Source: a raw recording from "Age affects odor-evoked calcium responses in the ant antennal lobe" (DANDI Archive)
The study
The authors image odour-evoked calcium signals in the antennal lobe of living clonal raider ants (Ooceraea biroi) and ask whether odour coding differs between nurse-like ants about two weeks old and forager-like ants about two months old. Ants received five general odorants or two alarm pheromones at 3% or 48% in paraffin oil, or the solvent.

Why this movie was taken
It is one of many trials in that comparison: a 60-day-old worker given 48% isopropanol, a general odorant, triggered from 2.4 to 7.4 s. GCaMP6s (brighter when calcium rises) is in Orco-positive olfactory sensory axons in the glomeruli. Right antennal lobe, two-photon; up is lateral, right anterior, though the picture may be rotated or mirrored. Top row: mean of 4 planes 25-70 µm deep; bottom: 4 planes 85-130 µm deep; glomeruli outside them are missed. Left: fluorescence. Right: dF/F against the first 3 volumes (dark grey no change, brighter a rise, black a fall). 40 volumes, 1.21 s apart, 0-47.18 s; 0.385 µm per pixel. Planes are aligned in x and y only: depth shifts can cause flicker or mottling, and bleaching slow dimming. Not chosen for what it shows; may be uneventful.

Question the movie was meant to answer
Does fluorescence in this lobe change around the isopropanol pulse, and if so where, when and for how long?

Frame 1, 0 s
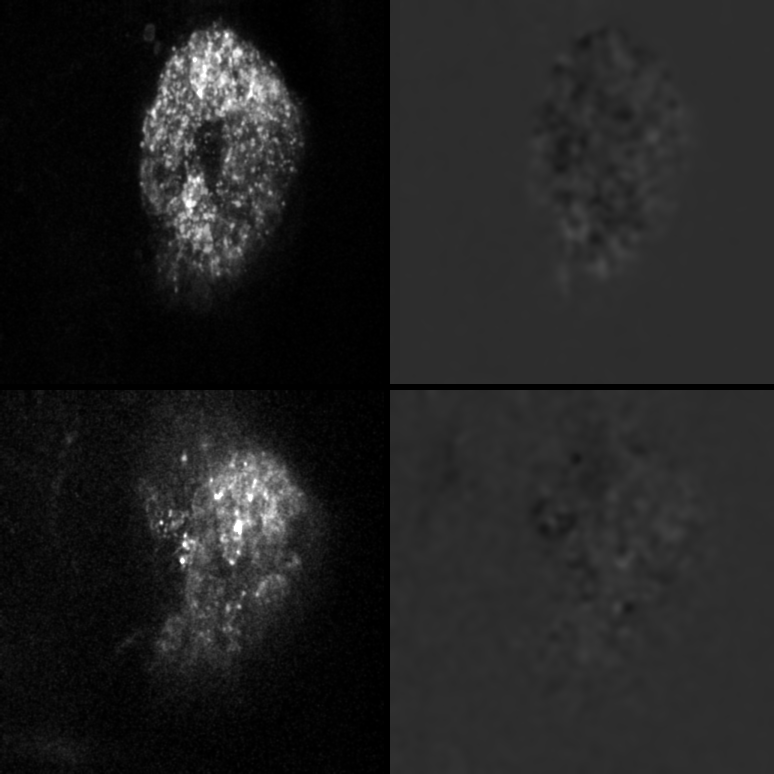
These are the axon endings of olfactory sensory neurons, at rest before the odour arrives. Each neuron's cell body sits in the antenna. From other work, odorants open receptor channels built from a tuned odorant receptor and the shared co-receptor Orco, and the resulting spikes travel to the antennal lobe and let calcium into the terminals. Neurons with the same receptor generally converge on one glomerulus, so an odour becomes a pattern of active glomeruli, passed to projection neurons and shaped by local interneurons. GCaMP6s here reports only the sensory input, not those partners. Clonal raider ants have about 500 glomeruli, and general odorants usually recruit few of them.

Labelled terminals pack the shallow lobe as dense puncta around a poorly labelled core, probably tracts or neuropil lacking Orco axons. In the deeper planes the label is dimmer and concentrated toward the lateral side. Brightness here reflects axon density and reporter level as well as resting calcium, so bright puncta need not be active.

The dF/F maps show only weak, fine mottling and no glomerulus-sized rise. This volume is itself part of the baseline, so the shallow mottling is most likely noise and slight depth shifts. Isopropanol, triggered from 2.4 s, will test which terminals respond.

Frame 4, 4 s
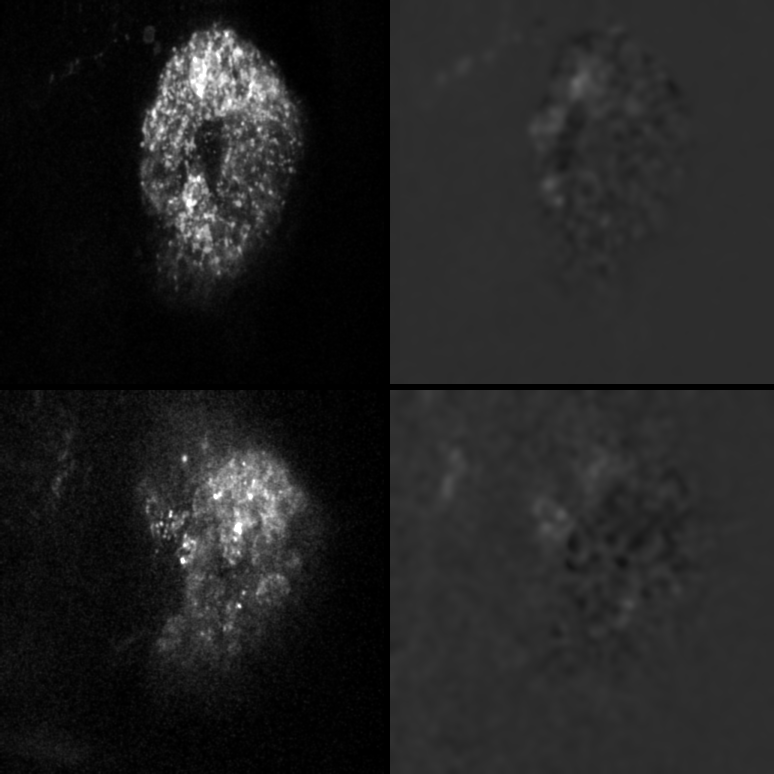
Within about a second of the isopropanol trigger, thin fibres lateral and posterior to the lobe light up, most likely because calcium is rising inside them. They were already brighter at about 2.4 s, around the trigger. By 4 s the shallow ones stand about seven times, and the deep ones about three and a half times, further above their surroundings than at the start. A small labelled profile beside the shallow fibres stays sharp and the lobe's own puncta have hardly changed, so a depth shift explains this poorly, though it cannot be excluded. What these fibres are is unknown, and airflow or the ant's own movement could drive them as well as odour.

Inside the lobe, a compact patch about 8 µm across near the lateral-posterior end of the shallow planes gains about 20%. It could be the first calcium entry into the endings of one sensory neuron type. Weaker gains lie along the posterior side at both depths, while parts of the deeper lobe darken faintly, as slight movement could produce. A real response should keep its place and stay filled as the tissue shifts.

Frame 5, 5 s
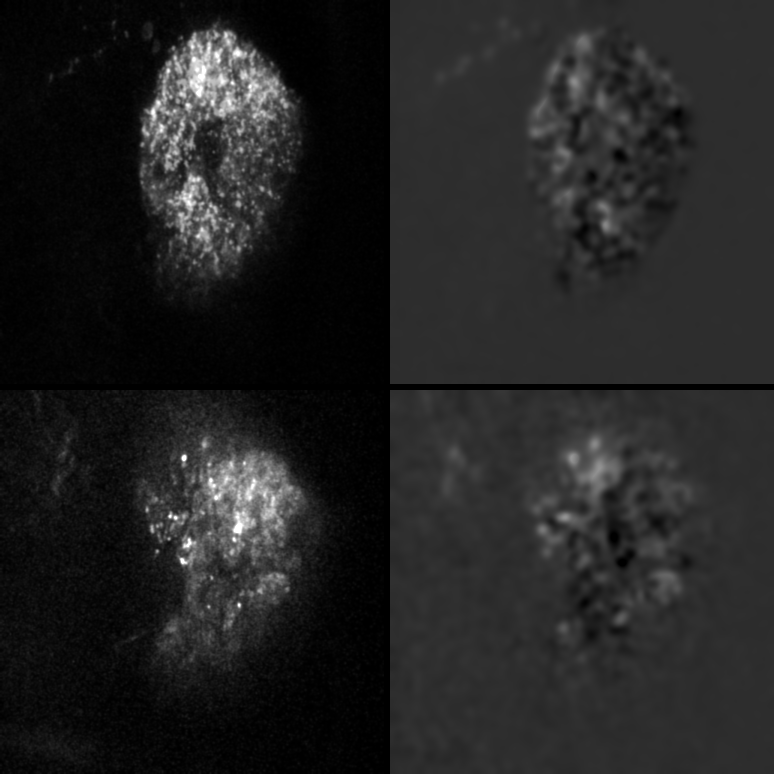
The lobe has most likely moved in depth during the isopropanol pulse, and odour-driven calcium entry is hard to separate from that. Across the shallow lobe, terminals now show strong gains and losses side by side at the scale of single puncta, and the puncta themselves are rearranged. A calcium rise would brighten a whole glomerulus without changing its texture, so different axon endings have probably entered the planes. The compact shallow patch near the lateral-posterior end is still raised, by about a third, at the site where it began before this displacement.

In the deeper lobe, the lateral-posterior edge brightens most, but separate bright puncta also appear there, which again suggests newly sampled axons. A rounded, glomerulus-sized patch near the anterior-medial edge gains about 20% over an outline already visible at 4 s, and a smaller patch just lateral to it gains about 14%. Either could be a response, or tissue moving into the planes.

The shallow fibres outside the lobe brighten further and the deep ones hold, so they do not share the lobe's abrupt change at this volume. Their rise is probably a separate calcium signal.

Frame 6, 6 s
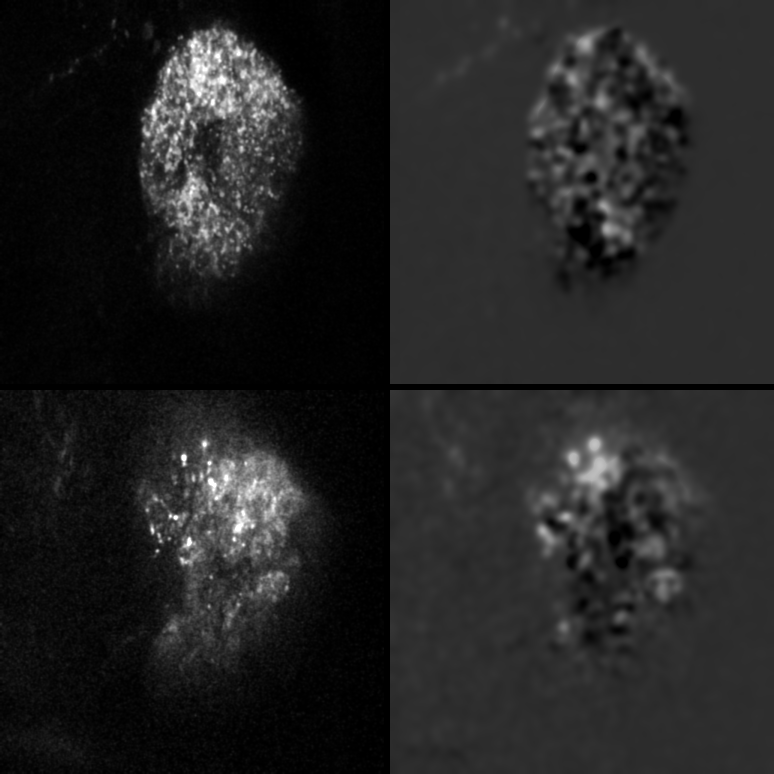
Some terminals may now be responding, because three glomerulus-sized sites keep or raise their gain while isopropanol is still on. In the deeper lobe, the rounded anterior-medial patch rises to about 30% with a sharper rim, and the smaller patch just lateral to it doubles to about 30%. The compact shallow patch near the lateral-posterior end holds at about 30%. That fits calcium entering the endings of a few sensory neuron types, but displacement is now at its largest, and the rim could equally be glomerular structure moving into the planes.

The deep lateral-posterior edge gains more, both in a diffuse patch and in two discrete bright spots already visible as puncta at 5 s. Rising calcium in a few axons could brighten them, though closer alignment with the planes would do the same. In the shallow lobe, puncta-scale gains and losses deepen, most at its medial end, where strong loss borders gain.

The shallow fibres outside the lobe reach their peak, about ten times their starting contrast, while the deep ones begin to fade. Odour responses need not stop promptly: in another ant, projection-neuron calcium often took several seconds to return after the odour ended (PMC2841603). Staying in place through tissue movement is therefore a better test than quick decay.

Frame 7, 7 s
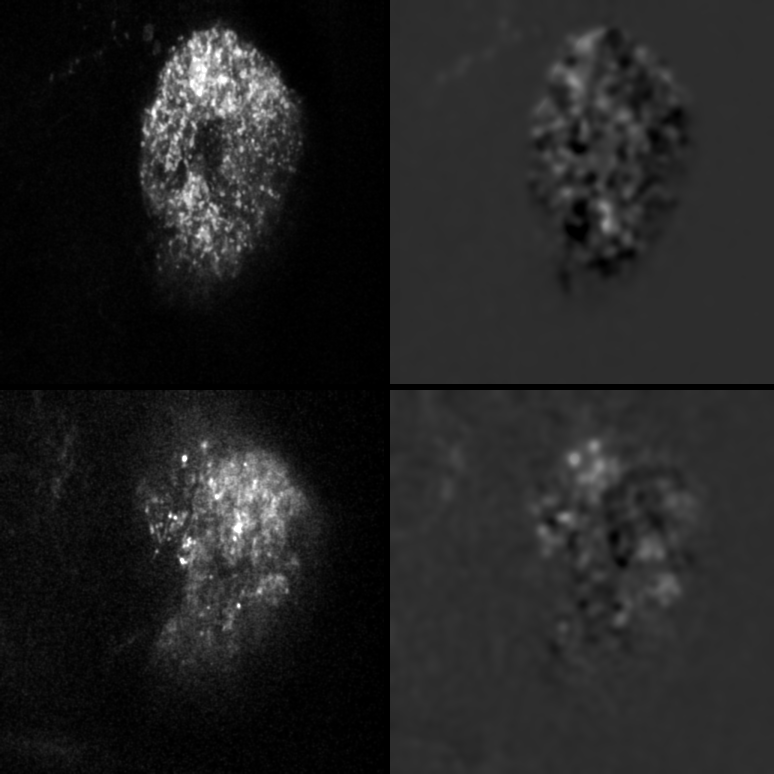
The lobe is probably settling part of the way back toward its baseline depth, so most of the 6 s mottling now looks like displacement rather than odour-driven calcium. In the deeper lobe, gains and losses shrink together: the lateral-posterior patch and its two puncta dim, and the dark mottling also softens. Terminals losing calcium would explain the fading gains, but not the simultaneous recovery of losses elsewhere. The shallow mottling eases too, though its medial gain and loss pair persists.

Not everything eases. The patch just lateral to the rounded anterior-medial candidate keeps its gain of about 30%, and the compact shallow lateral-posterior patch returns to about a third above baseline, while the mottling around both fades. Weak calcium entry in one or two glomeruli therefore remains possible there. The rounded candidate itself weakens and loses its sharp rim, suggesting the rim was partly glomerular structure passing through the planes.

The shallow fibres outside the lobe begin to fade from their peak. This volume straddles the nominal 7.4 s offset, so timing alone does not show what ended either the fibre signal's rise or the displacement.

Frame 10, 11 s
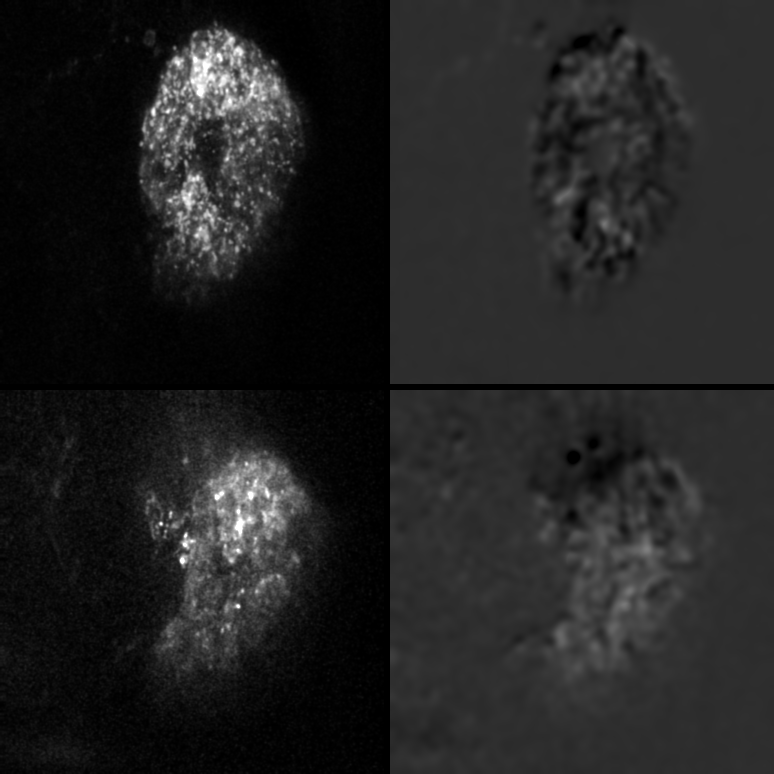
The deeper lobe swings abruptly the other way in depth, probably with some tilt, about 3 to 4 s after isopropanol ends. The mottling had eased by 8 s and partly returned at 10 s, before the deep pattern reversed within one volume by 11 s. The same two lateral-posterior puncta that read as gains are now losses of 40 to 50%, so those axons have most likely left the planes. The lateral rim of the shallow lobe also loses signal. Terminals across the deep medial half brighten by about 20%. Delayed calcium cannot be excluded, but the fine, streaky texture favours newly sampled tissue.

This reversal is a useful test. The rounded anterior-medial candidate becomes a rim around a darker centre, as a shifted slice would. The patch just lateral to it instead keeps a gain of 25 to 30% from 8 to 11 s, through opposite displacements, which makes weak calcium entry there more likely. The compact shallow lateral-posterior patch stood out at about 30% while mottling was low at 8 and 10 s, then halves at 11 s, so calcium and movement remain mixed there.

The fibres outside the lobe fade smoothly throughout, without a step at the reversal. That is hard to explain by depth and fits calcium clearing from them.

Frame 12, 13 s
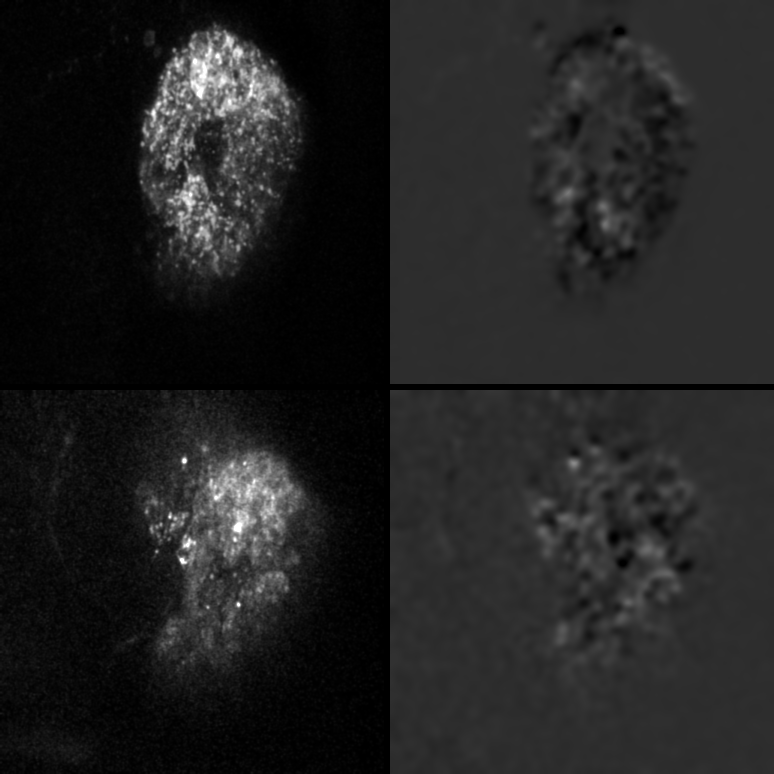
The lobe swings back toward its baseline depth over about 2.4 s, undoing most of the 11 s excursion. The best-defined of the two lateral-posterior puncta in the deeper lobe returns in two steps, partly by 12 s and above baseline by 13 s, so those axon endings had left the planes rather than lost calcium. The broad medial gain still holds at 12 s, then falls away in the last step. Decaying calcium could dim those terminals, but it would not restore the lateral ones, so displacement explains both more simply.

The return is incomplete or tilted: new punctum-sized losses appear mid-lobe, and the shallow terminals keep their gain and loss mottling. The anterior-medial candidate still shows a rim around a near-baseline centre, which better fits an altered slice through a glomerulus's border.

The patch just lateral to it again behaves differently, at about 32% at 12 s and 25% at 13 s, more than 5 s after isopropanol. Weak lingering calcium remains plausible there. The fibres outside the lobe keep fading smoothly through this swing, the shallow ones to about three times their starting contrast, as clearing calcium would and a returning slice would not.

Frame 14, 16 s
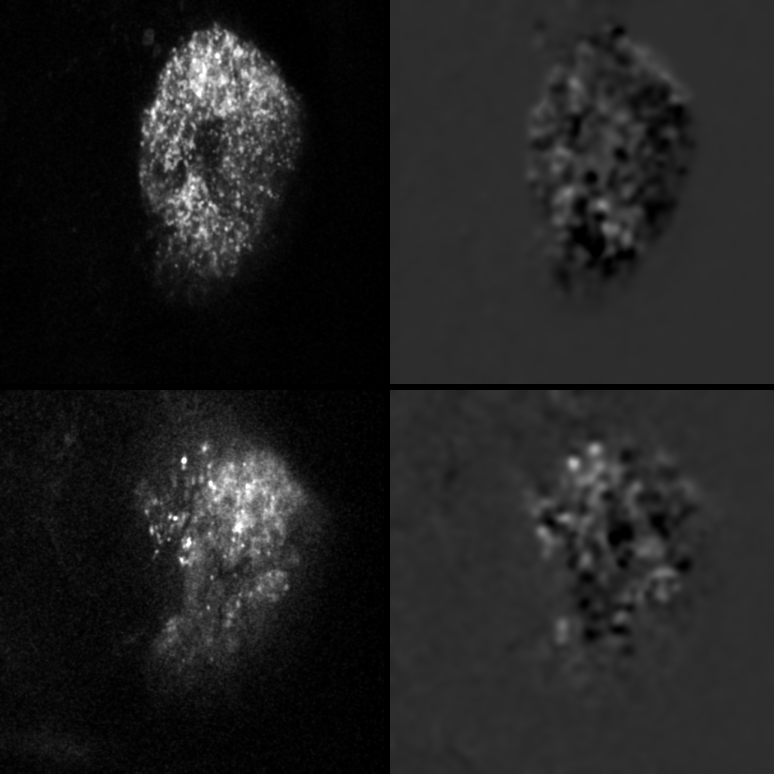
The lobe has probably moved past its baseline depth and back toward the position it held during the isopropanol pulse. Over about 2.4 s, gains and losses strengthen together at both depths. In the deeper lobe both lateral-posterior puncta brighten again, while a bright medial punctum fades and is gone by the end, and new losses run down the medial half. The shallow terminals regain their gain and loss pairs, with the deepest losses at the medial end, much as at 6 s, and along the anterior side.

This is a useful natural control: about 8 s after the odour ended, a pattern resembling that at 6 s returns, so movement alone can produce most of it. It does not bring everything back. The fibres outside the lobe go on fading, and the compact shallow lateral-posterior patch gains about 20% rather than the 30% seen during the pulse, so both exceeded what this displacement alone explains.

The anterior-medial rim returns with the movement, and a shifted slice explains it best. The patch just lateral to it holds at 25 to 30%. A long plateau does not rule out calcium, since responses in olfactory terminals need not decay steadily, but this position could also favour that patch.

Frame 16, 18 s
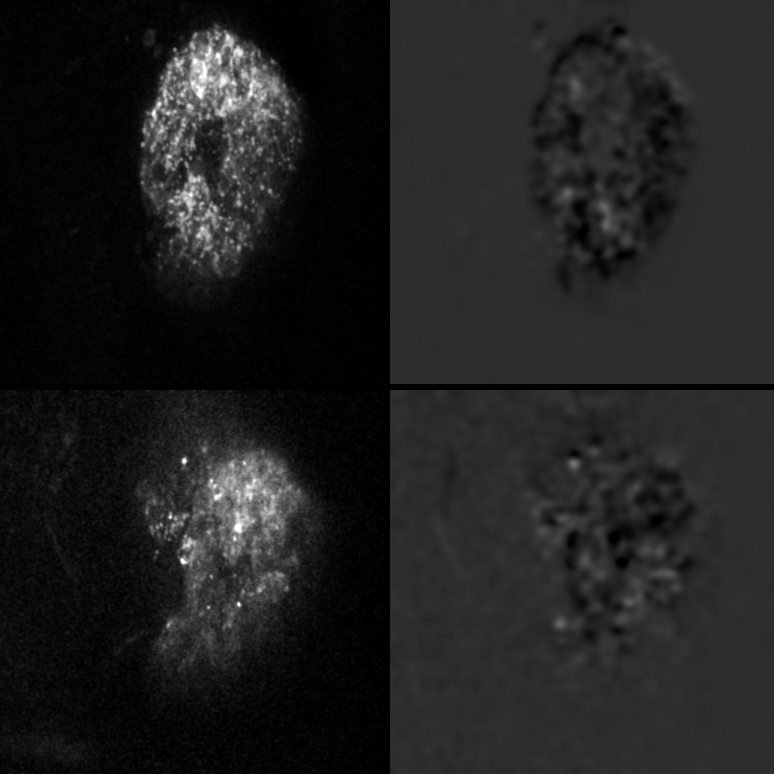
The lobe holds its displaced position for about one more volume, then jumps part of the way back toward baseline depth by 18 s. Deep gains and losses weaken together in that single step, which falling calcium alone would not produce. One of the two lateral-posterior puncta drops to near baseline while the better-defined one stays weakly above it. The medial punctum that had vanished by 16 s reappears, as expected if its axon ending has re-entered the planes.

The return is not exact. The shallow lobe gains a thin, nearly continuous loss along its lateral and posterior border and its poorly labelled core looks larger, so a different cross-section is probably being sampled. A fine curved fibre beyond the deep lobe's posterior side also becomes clearer; it is not one of the fibres that lit up during the pulse, which are still fading.

The anterior-medial candidate dims with this jump to a faint, streaky remnant, which favours movement. The patch lateral to it, which had ignored the 11 s reversal, also halves in this step, from about 21% to 11%. Its plateau over the preceding 10 s may therefore combine weak calcium with a favourable slice, and the two cannot be separated here.

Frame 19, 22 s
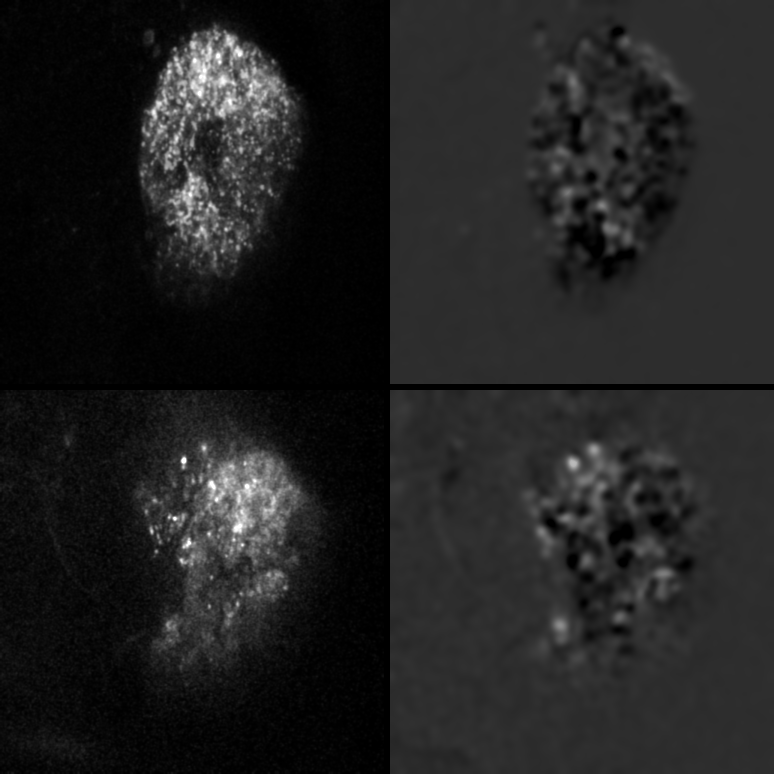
The lobe settles a little closer to its baseline depth by 19 s, then swings back over about 2.4 s toward the position it held during the isopropanol pulse and again at 16 s. At 19 s mottling is weakest at both depths. It then builds, fastest in the last step, as the two lateral-posterior puncta of the deeper lobe brighten together and the medial punctum that reappeared at 18 s disappears again. The shallow terminals regain strong gain and loss pairs, deepest medially. This repeat of the 16 s pattern, without odour, again favours displacement.

The anterior-medial candidate follows the same cycle: as a whole it is at baseline at 19 s, with only streaks around it, and regains a streaky rim by 22 s. The patch just lateral to it varies less, between about 12 and 18%, well below its earlier plateau.

A medial-posterior spot does not follow this cycle neatly, because it stays above baseline throughout, by about 18% at 19 s and 50% at 22 s. Tilt could produce this, but spontaneous calcium entry cannot be excluded; a delayed isopropanol response seems unlikely 12 to 15 s after the pulse. The fibres that lit up during the pulse are back near their starting contrast and stay quiet as the displaced position returns.

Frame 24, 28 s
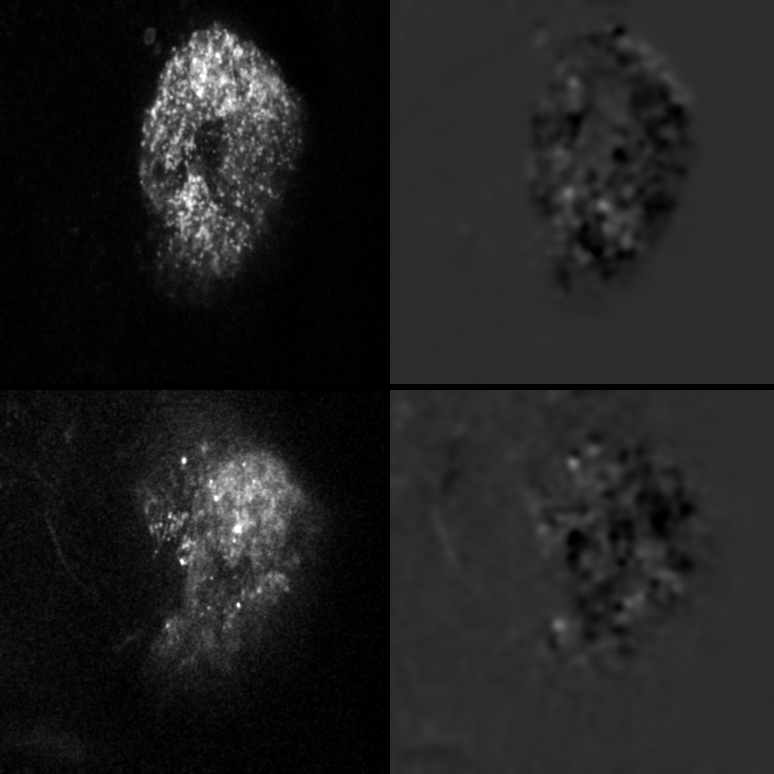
The lobe holds the displaced position it reached at 22 s for about 2 to 4 s, then moves part of the way back toward baseline depth, much as it did at 18 s. The shallow terminals recover first, their mottling easing stepwise from 25 s, whereas most of the deep change comes in the last step to 28 s. The tissue is therefore probably tilting or deforming rather than moving as a rigid block. In that step both deep lateral-posterior puncta dim, the medial punctum reappears, the fine curved fibre beyond the posterior side sharpens and the poorly labelled shallow core looks larger, the same combination as at 18 s.

The anterior-medial candidate holds until 27 s, then dims to streaks with this jump, again as displacement predicts. The medial-posterior spot dims only modestly; a lasting change of slice explains it most simply, though I cannot rule out the spontaneous calcium left open at 22 s. Losses also persist along the anterior side at both depths, so the return is incomplete. Nothing new here looks like an isopropanol response.

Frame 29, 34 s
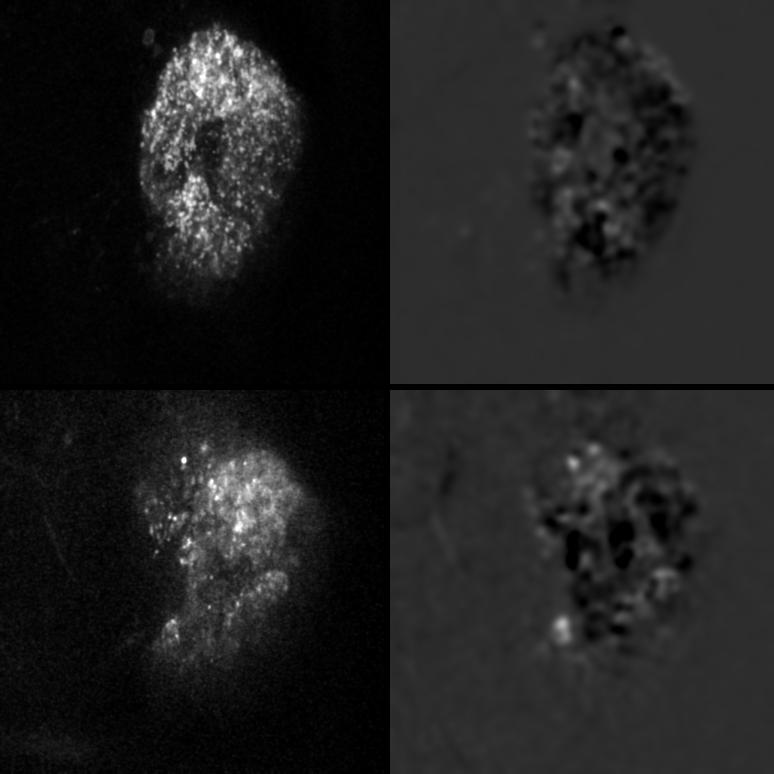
The lobe drifts slowly back toward the displaced position of 16 and 22 s, then takes a larger step at 33 s and largely holds there. In the deeper lobe, two mid-lobe losses deepen gradually from 29 s as their puncta dim or disappear. At 33 s the lateral-posterior puncta and a patch between them brighten together, while the medial punctum is gone by 34 s and the fibre fades. The shallow terminals change less, their medial loss deepening and then easing slightly, which again suggests tilt or deformation.

The medial-posterior spot brightens most clearly, in the same step. The fluorescence now shows a small ring of puncta there, so a glomerular border entering the planes is the likeliest cause; spontaneous calcium entry could add to it. The anterior-medial candidate again shows a streaky arch rather than a filled glomerulus. About 25 s after isopropanol, these renewed gains are unlikely to be an odour response.

